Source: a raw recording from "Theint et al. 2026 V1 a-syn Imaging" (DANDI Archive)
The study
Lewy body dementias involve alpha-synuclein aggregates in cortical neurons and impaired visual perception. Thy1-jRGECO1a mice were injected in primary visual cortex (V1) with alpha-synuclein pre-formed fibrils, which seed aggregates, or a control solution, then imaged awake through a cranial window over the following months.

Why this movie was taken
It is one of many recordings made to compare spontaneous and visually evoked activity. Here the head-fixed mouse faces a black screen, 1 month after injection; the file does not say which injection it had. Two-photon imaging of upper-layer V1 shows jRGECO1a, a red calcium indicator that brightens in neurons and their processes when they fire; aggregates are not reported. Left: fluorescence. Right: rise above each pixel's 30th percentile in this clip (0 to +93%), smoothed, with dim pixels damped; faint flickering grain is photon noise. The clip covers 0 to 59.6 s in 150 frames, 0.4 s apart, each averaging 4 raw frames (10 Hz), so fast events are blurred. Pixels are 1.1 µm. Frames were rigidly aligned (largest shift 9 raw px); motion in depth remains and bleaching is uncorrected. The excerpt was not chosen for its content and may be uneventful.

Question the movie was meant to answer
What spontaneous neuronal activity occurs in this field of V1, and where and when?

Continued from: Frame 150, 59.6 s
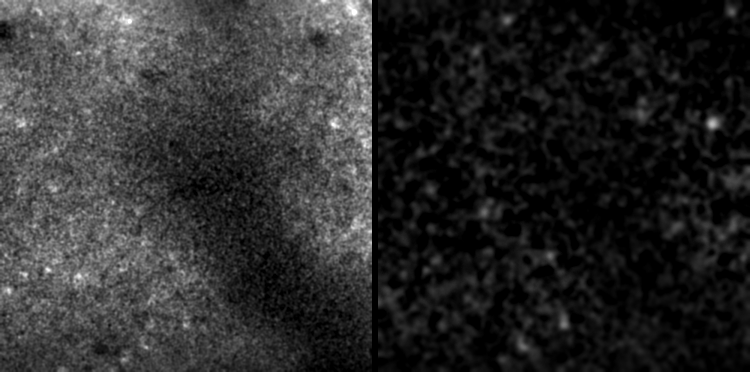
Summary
In superficial V1, spiking admits calcium that brightens jRGECO1a; in Thy1-jRGECO1a mice the signal then halves in about 0.11 to 0.18 s (PMC6181368), so single bursts can rise and clear within one or two frames. Most fluorescence here comes from neuropil, and somata, 10 to 12 µm across, appear as rims around darker, indicator-poor nuclei. Most firing is sparse and staggered. Several cells burst repeatedly: the left-edge cell (7.2, 9.2, 14.8, 30.4 and 38.8 s), the lower-left-edge cell (15.6 to 16.4, 18.4 to 20.4 and 33.6 s), a right-edge cell (18.4, 22.8, 26.4 and 33.2 s), and a lower-edge cell (40.4 s, then bouts to 53 s). Clear single events include a lower-left soma (16.8 s), one beside the vessel shadow (41.2 s) and one at its margin (48.0 s). In two episodes, 5.6 to 7 s and 37 to 39 s, many cells fire together. Field-wide rises of 8 to 16% recur, most lasting one frame and some a second or more; they are probably neuropil activity.

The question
The movie answers this fairly well. Spontaneous activity is sparse single-cell firing on both sides of the vessel shadow, plus two group events of up to eight or nine cells in a frame, and brief neuropil flashes. Many cells can be matched to the same resting ring before and after. Dark profiles and inactive tissue keep their contrast, so movement in depth is minor: slight around 39 to 41 s, with a small lasting change from about 42 s. Field-wide rises coincide with more active cells than chance alignment gives (correlation 0.44, against at most 0.17 after time shifts), and some are stronger on one side, but fluctuating excitation cannot be fully excluded. Spike rates cannot be read from it, and low signal within the shadow could hide activity. Nothing here can be linked to alpha-synuclein.

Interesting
1. The events at 5.6 and 37 to 39 s share about six cells, where about two are expected by chance. A recurring ensemble is likely, as known in spontaneous V1 activity (PMC8376248). Confidence is moderate, since there are only two events. Longer recordings would show whether the group returns.

2. Neuropil flashes often last one 0.4 s frame and do not always recruit somata, as at 11.2 s. They could reflect synchronous axonal or dendritic input, perhaps tied to movement or arousal. Confidence is moderate; the behavioural link is a guess. The unaveraged 10 Hz data, a calcium-independent reference signal and recordings of running, face and pupil would test it.

3. The lower-edge cell is nearly silent until 40.4 s, then bursts until about 53 s. It may have entered an active state, or the small drift after 40 s may have brought more of it into focus. The deep dips between bursts favour firing. Confidence is moderate; volumetric imaging would decide.

